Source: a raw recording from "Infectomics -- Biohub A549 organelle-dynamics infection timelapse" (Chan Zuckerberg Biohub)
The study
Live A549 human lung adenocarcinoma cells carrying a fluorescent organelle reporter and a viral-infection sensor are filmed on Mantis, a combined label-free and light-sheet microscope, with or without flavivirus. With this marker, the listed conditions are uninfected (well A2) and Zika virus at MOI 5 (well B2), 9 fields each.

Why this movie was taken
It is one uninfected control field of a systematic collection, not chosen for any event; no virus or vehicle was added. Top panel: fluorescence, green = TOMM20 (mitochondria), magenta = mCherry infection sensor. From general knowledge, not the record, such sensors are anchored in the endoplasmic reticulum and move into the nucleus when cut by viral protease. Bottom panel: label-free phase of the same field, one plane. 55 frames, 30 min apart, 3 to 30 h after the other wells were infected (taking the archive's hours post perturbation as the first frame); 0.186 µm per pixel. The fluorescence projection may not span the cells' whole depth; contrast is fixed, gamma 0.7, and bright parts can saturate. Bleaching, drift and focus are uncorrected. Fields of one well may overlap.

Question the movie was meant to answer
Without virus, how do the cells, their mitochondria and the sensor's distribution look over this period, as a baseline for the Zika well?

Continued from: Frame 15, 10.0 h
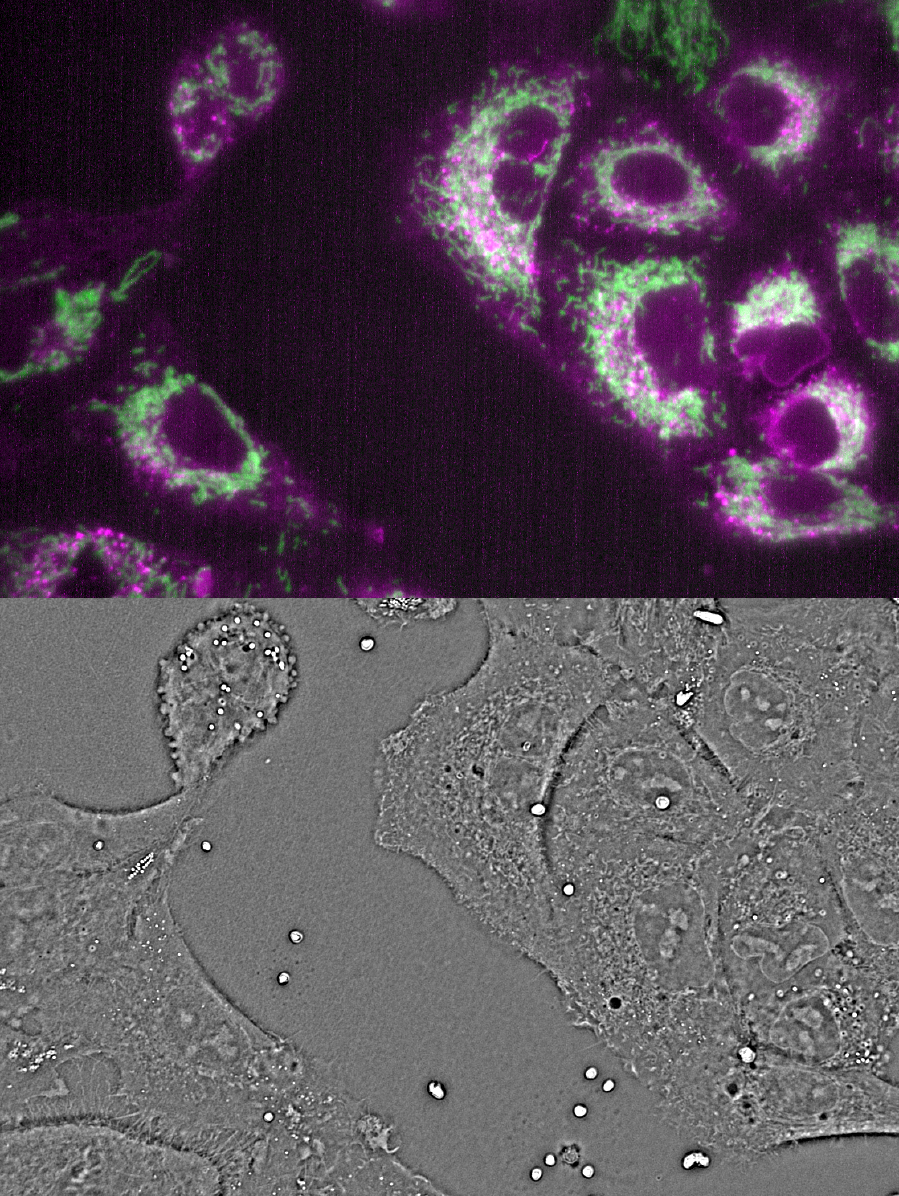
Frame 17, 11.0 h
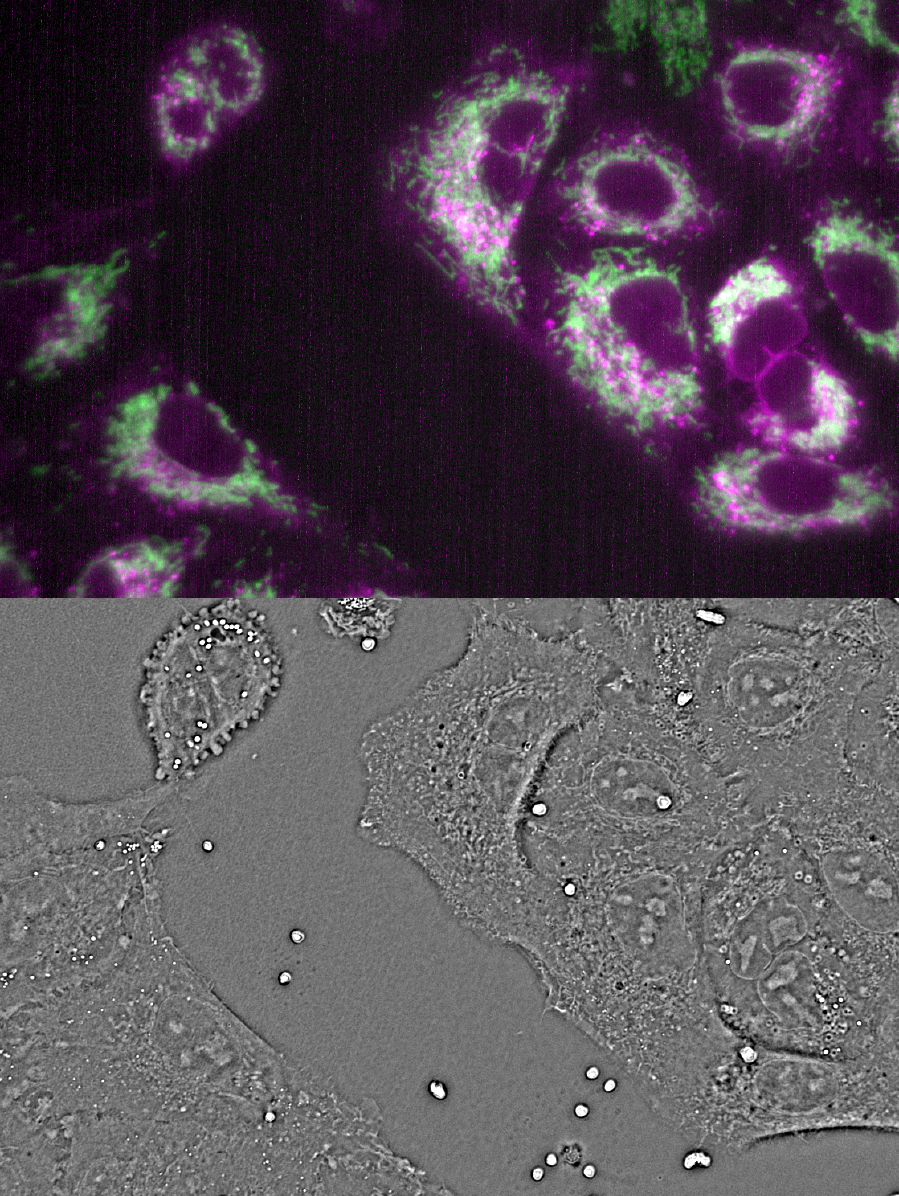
The group containing the front cell is shifting toward the open ground together. The front cell's tip gains about 2 µm and its TOMM20 filaments extend gapward, while the nuclei and mitochondrial masses of cells behind also move a few micrometres the same way. Pull through cell contacts and traction by each cell could both contribute.

The newest daughters' nuclei meet by 11.0 h, their sensor rims abutting along a bright line. Mitochondria again crowd the outer sides, so the lower daughter's loss of polarity was temporary. No cell border is clear between them; overlap is likely, but failed abscission is possible. Several nuclei share a slightly stronger, even mCherry haze, perhaps from focus, arguing against cell-specific cleavage. A cell behind the front cell, at the field's edge, carries TOMM20 but very little sensor, so it could not report cleavage whatever happened to it.

In the opposite group, the lowest cell has almost certainly divided. By 10.5 h two compact cells with a new boundary and separate TOMM20 masses replace the rounded one, partly beyond the field edge, and both are flattening at 11.0 h. The older pair stays blebbed, with two clear mitochondrial rings, probably around two nuclei.

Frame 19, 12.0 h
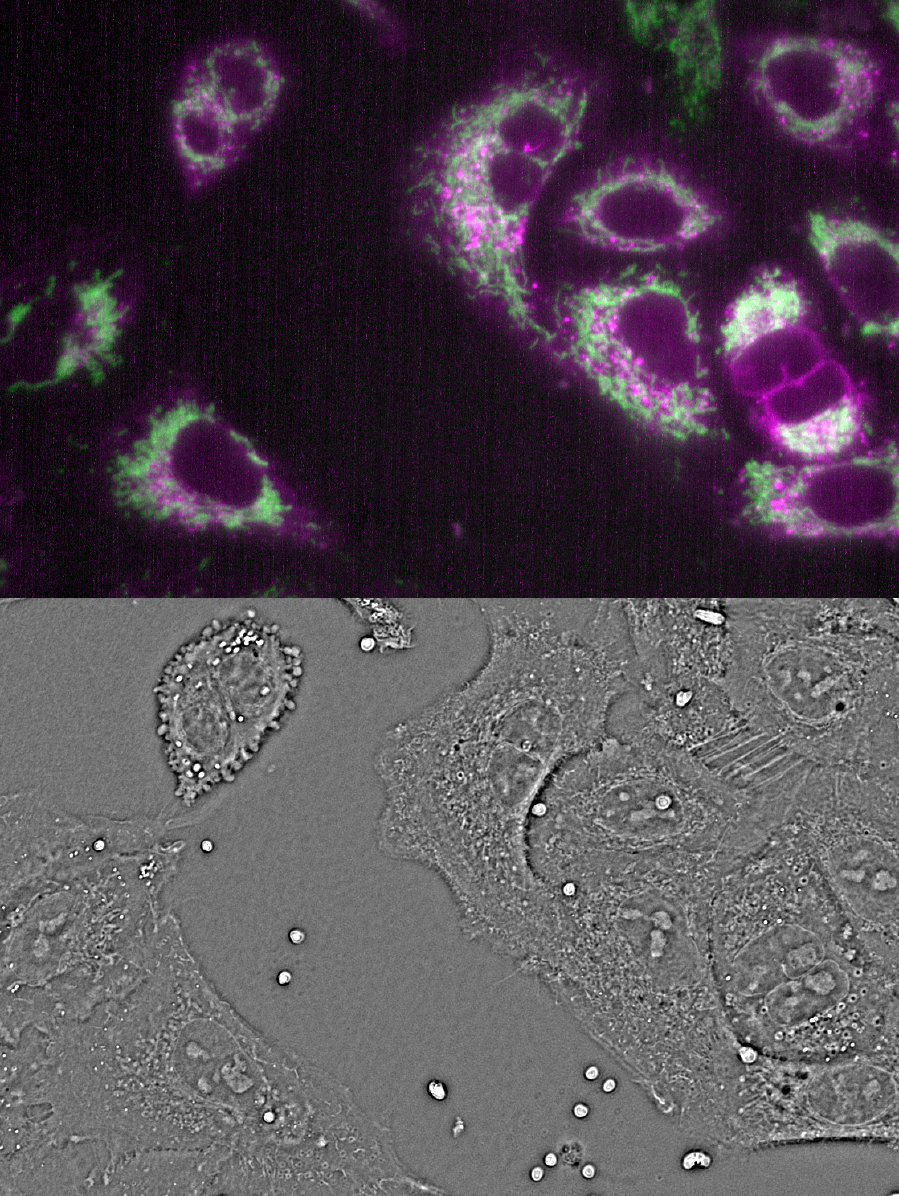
The group beside the gap has reversed its brief collective advance. The front cell's leading edge falls back about 3 µm, its nuclei and those behind shift the same way, and two outer cells move farther: the uppermost by about 8 µm and the lowest by about 10 µm. As the uppermost leaves, parallel fibres appear across the opening space, probably retraction or stress fibres under load, while the neighbour with the mitochondrial ring and its nucleus narrow, the ring pointing toward those fibres. Tension through contacts could explain this, though each cell may simply be crawling.

The newest daughters' nuclei press together along a longer, flatter interface, still lined by sensor, and their mitochondria condense into caps on opposite outer sides. Confinement probably drives both changes. A single binucleate cell now looks more plausible, since no border is resolved, but closely apposed daughters remain possible.

The older pair keeps two nuclei and blebs. As the neighbour that first tethered it retracts, the attachment thins to strands and nearly releases. No nucleus shows cleavage-like filling with sensor.

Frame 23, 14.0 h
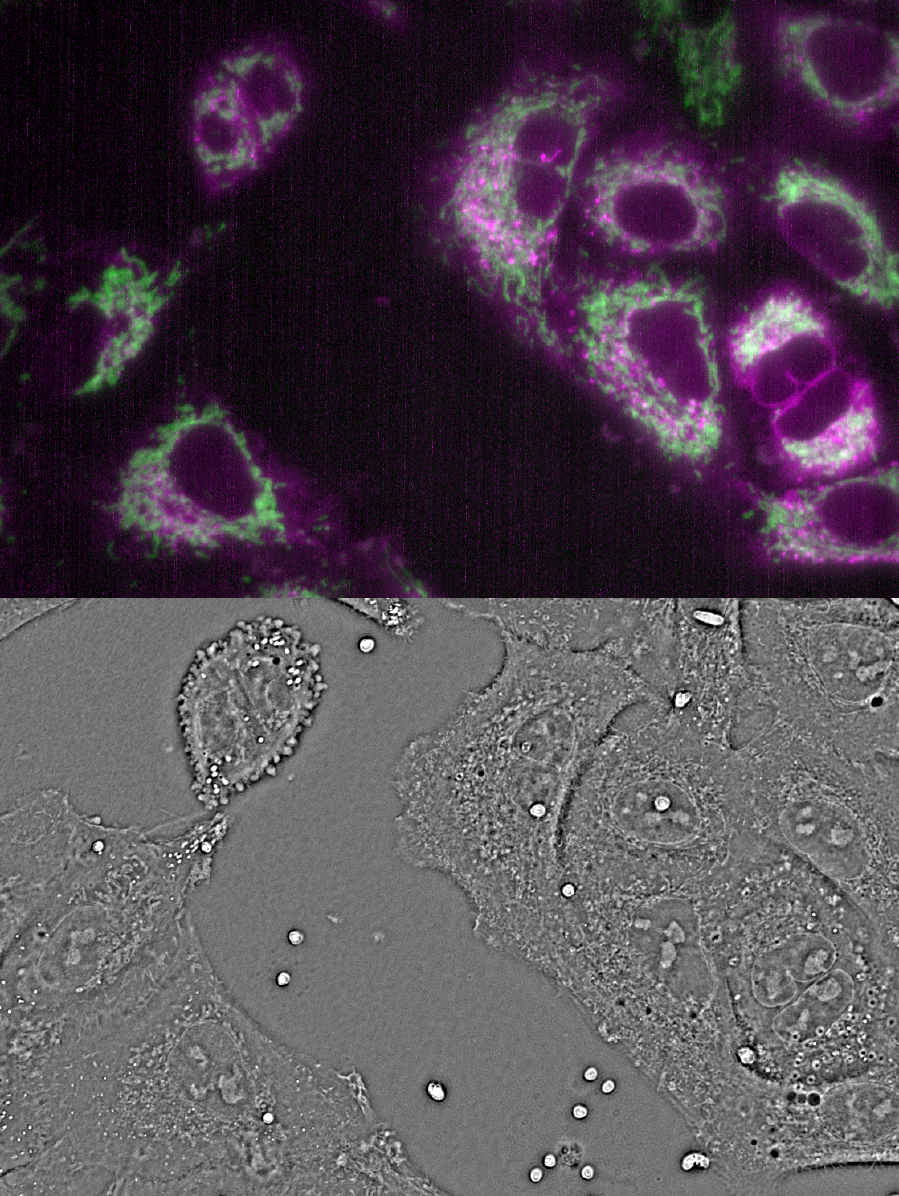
The group beside the gap relaxes from the tension it appeared to be under. The cell with the mitochondrial ring regains a rounder nucleus by 12.5 h, and its mitochondria then spread from a tight, pointed ring into a wide halo. Meanwhile, the parallel fibres across the opening space disappear by 13.0 h as cells cover it again. This supports transient mechanical stretching, although independent respreading remains possible. The front cell still gives up another 3–4 µm of ground, with its nuclear profiles moving back too.

The newest daughters' nuclei stay pressed together and shift against each other, while the lower mitochondrial cap broadens around its nucleus. The upper nucleus keeps its sensor-lined fold, so this lobing lasts for hours. Their gapward neighbour now lines its daughter-facing nuclear edge with mitochondria.

The older pair did not detach. The second, mitochondria-rich neighbour has taken over the side of the gap beside it, and a granule-filled tip reaches the pair again by 13.5 h, probably that cell's. The pair still blebs without spreading, 10.5 h after division was seen. Sensor shows no cleavage-like nuclear filling.

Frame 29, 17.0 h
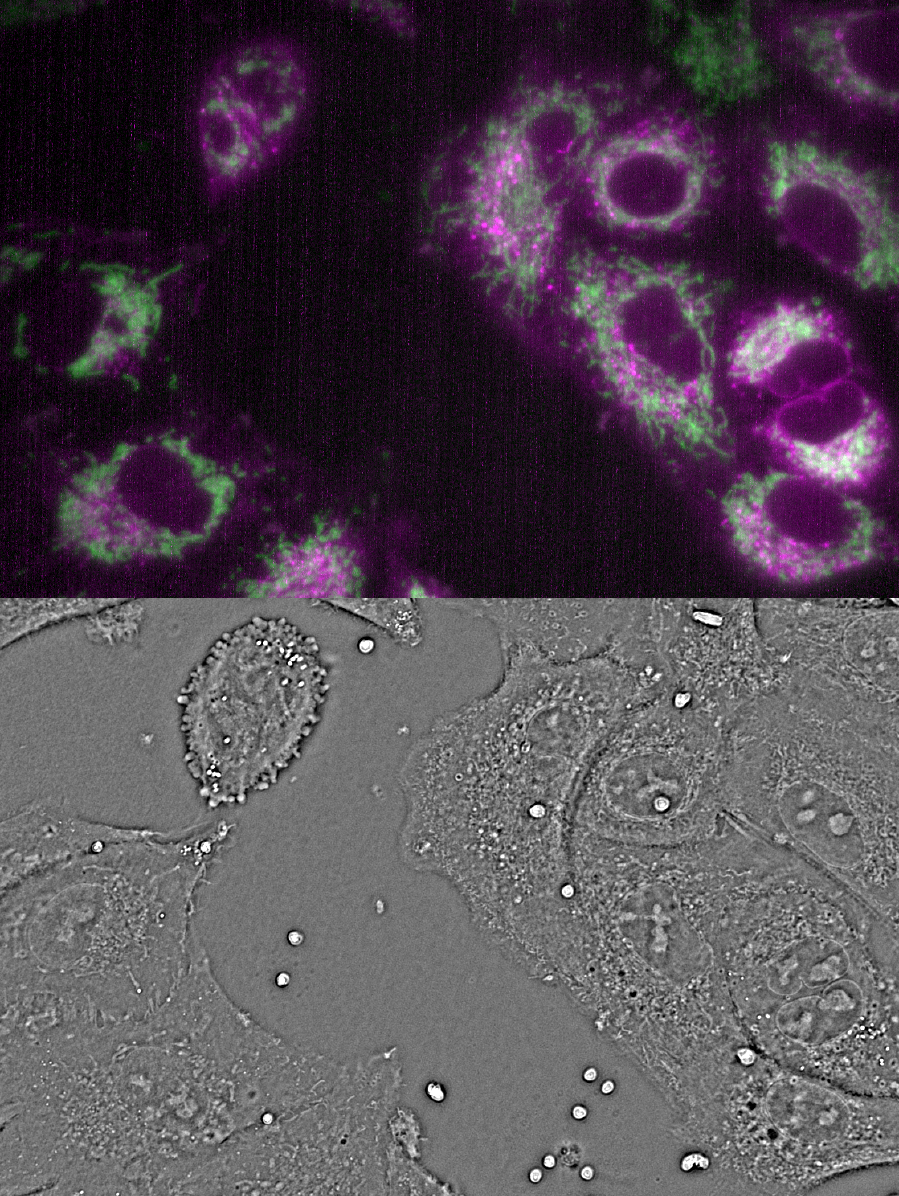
The cells keep exchanging places without a coordinated advance into the gap. The cell below the newest daughters crawls about 9 µm gapward, and its mitochondria wrap around its nucleus but leave the daughter-facing side bare, probably because contact limits space there. In the opposite group, the lower cell's nucleus moves about 10 µm away from the gap while a mitochondria-rich neighbour comes up from the field's lower edge, mostly after 15.5 h. The front cell's edge ruffles briefly but gains no lasting ground.

The ring cell's mitochondrial halo tightens again by 16.5 h, now around a rounder nucleus, so compaction alone does not indicate stretching.

The newest daughters' nuclei and mitochondrial caps stay paired inside what phase suggests is one outer boundary, favouring a binucleate cell without proving it. The sensor line between them weakens by 17.0 h, perhaps through focus or nuclear sliding. The older pair still blebs without spreading, its mitochondrial rings less regular. No nucleus shows cleavage-like sensor filling.

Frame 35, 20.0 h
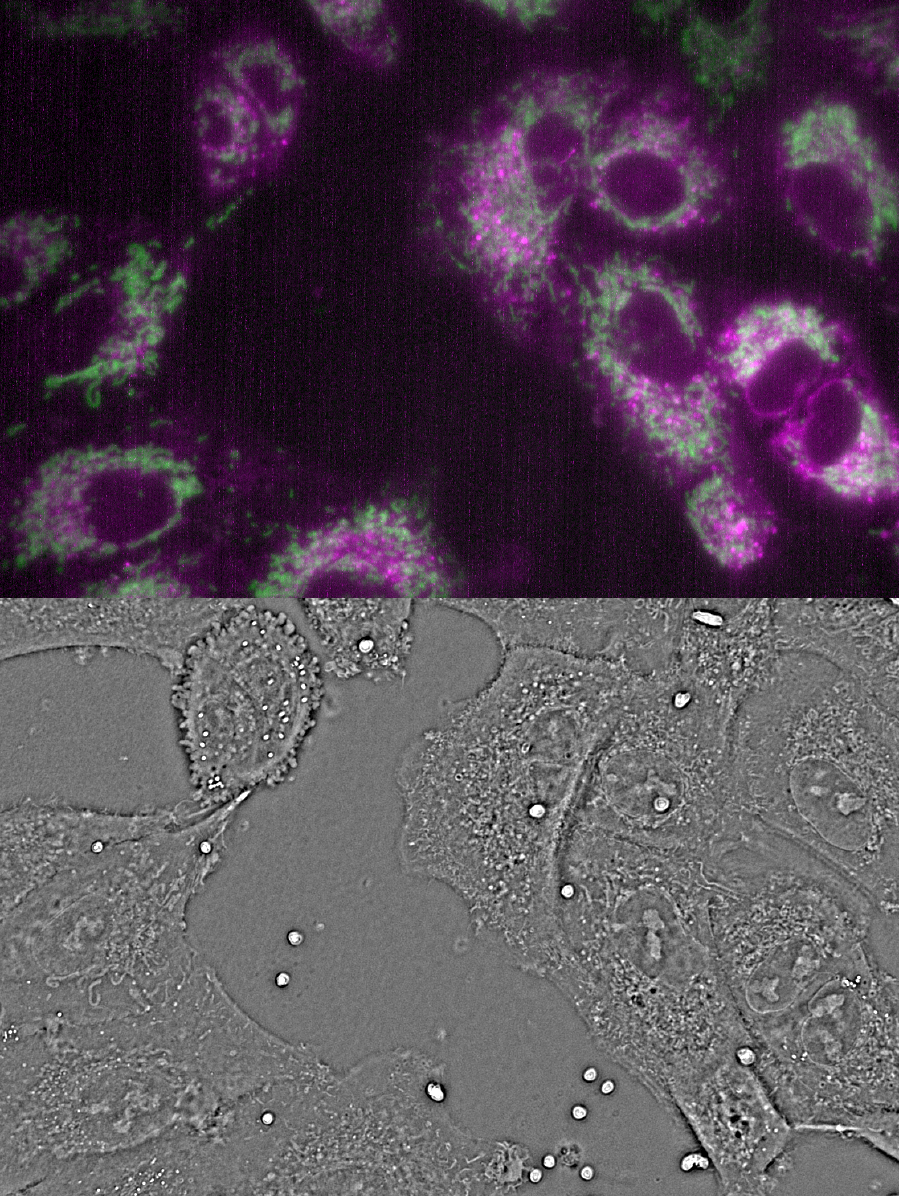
The cell below the newest daughters divides. It is still spread with a perinuclear mitochondrial network at 18.0 h, rounds up by 18.5 h with mitochondria pushed around a clear central zone, and is two round cells by 19.0 h. Each inherits TOMM20-labelled mitochondria and sensor puncta. The daughters then move apart; by 20.0 h the one still in view is flattening and joined by a thin strand toward its sister beyond the field edge. The strand is probably a late cytokinetic bridge or a retraction tether.

The paired nuclei shift to an oblique axis and open a narrow space, so each sensor-lined envelope is now distinct. Binucleate or adjacent cells both remain possible.

In the opposite group, the neighbour tethered to the older pair elongates its mitochondria into its tip from 19.0 h, consistent with microtubule transport or stretching. The pair still blebs. The cell from the lower edge spreads further into the gap. No nucleus shows cleavage-like sensor filling.

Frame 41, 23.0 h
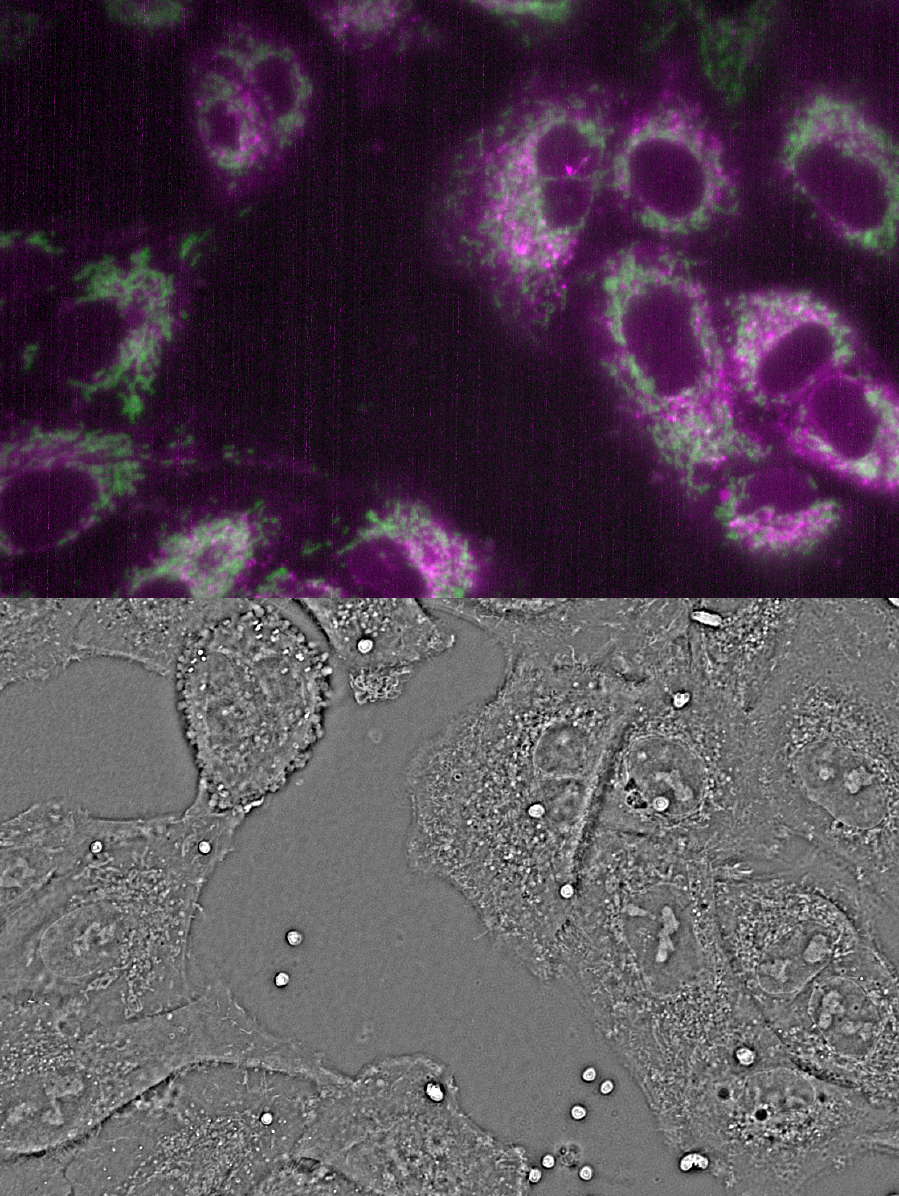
The newly visible daughter re-enters interphase while another cell divides. By 20.5 h the daughter is flattening beside its neighbour, its strand gone; TOMM20 and sensor puncta form a cap on one side of a nucleus with diffuse mCherry. That haze is about 20% above the paired nuclei's at 20.5 h and still about 15% above at 23.0 h, as the cell spreads. Cell thickness or free mCherry retained after mitosis could explain it, so a modest post-mitotic nuclear haze lasting hours is not evidence of infection.

The cell entering the gap from below gathers sensor in an arc around its nucleus at 21.0–21.5 h and is round on radiating retraction fibres at 22.0 h. By 22.5 h a compact cell is respreading with a nucleus beside its mitochondria, and a second mitochondria-bearing cell appears next to it at the field's lower edge. This is very probably a division, though the split falls between frames and partly beyond the edge.

The front cell's two nuclear profiles are again sharply separated by a sensor-lined boundary. The cell behind it gains a cluster of dark vacuoles beside its nucleus. Beside the older pair, the neighbour withdraws the mitochondrial strand from its tip by 20.5 h, so that extension was temporary; the pair still blebs.

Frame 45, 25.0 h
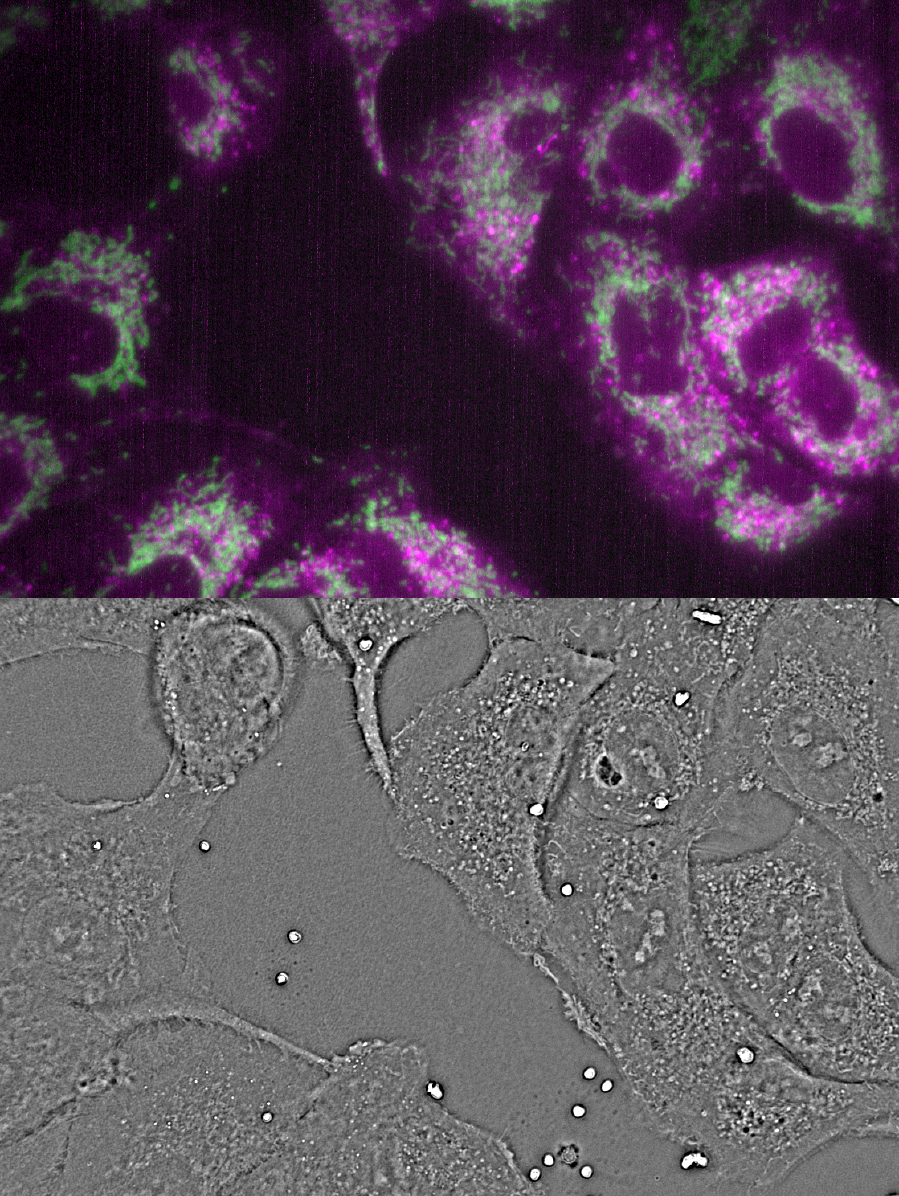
A cell from beyond the field edge reaches across the gap toward the front cell. Its short, ruffled protrusion at 23.0 h extends about 22 µm by 24.0 h, carrying mitochondria and sensor, then stops and thins, with its tip touching or lying very near the front cell's edge from 24.0 to 25.0 h. Actin-driven protrusion followed by tension along an anchored process could explain this, though adhesion is not shown. The front cell itself regains 3–5 µm toward the gap.

The older pair's blebbing is weaker at 25.0 h after many hours of activity: one side is smooth while blebs remain on the other. Its cortex may be relaxing, at least for the moment, but the pair has not spread. Only one mitochondrial mass remains clear, perhaps through rearrangement or focus.

The newest paired nuclei's neighbour, toward the gap, gains mitochondria and sensor puncta across its nuclear outline, probably lying over or indenting it. Front-cell mitochondria likewise obscure its lower nuclear profile. These are discrete overlays, not cleavage-like nuclear filling.

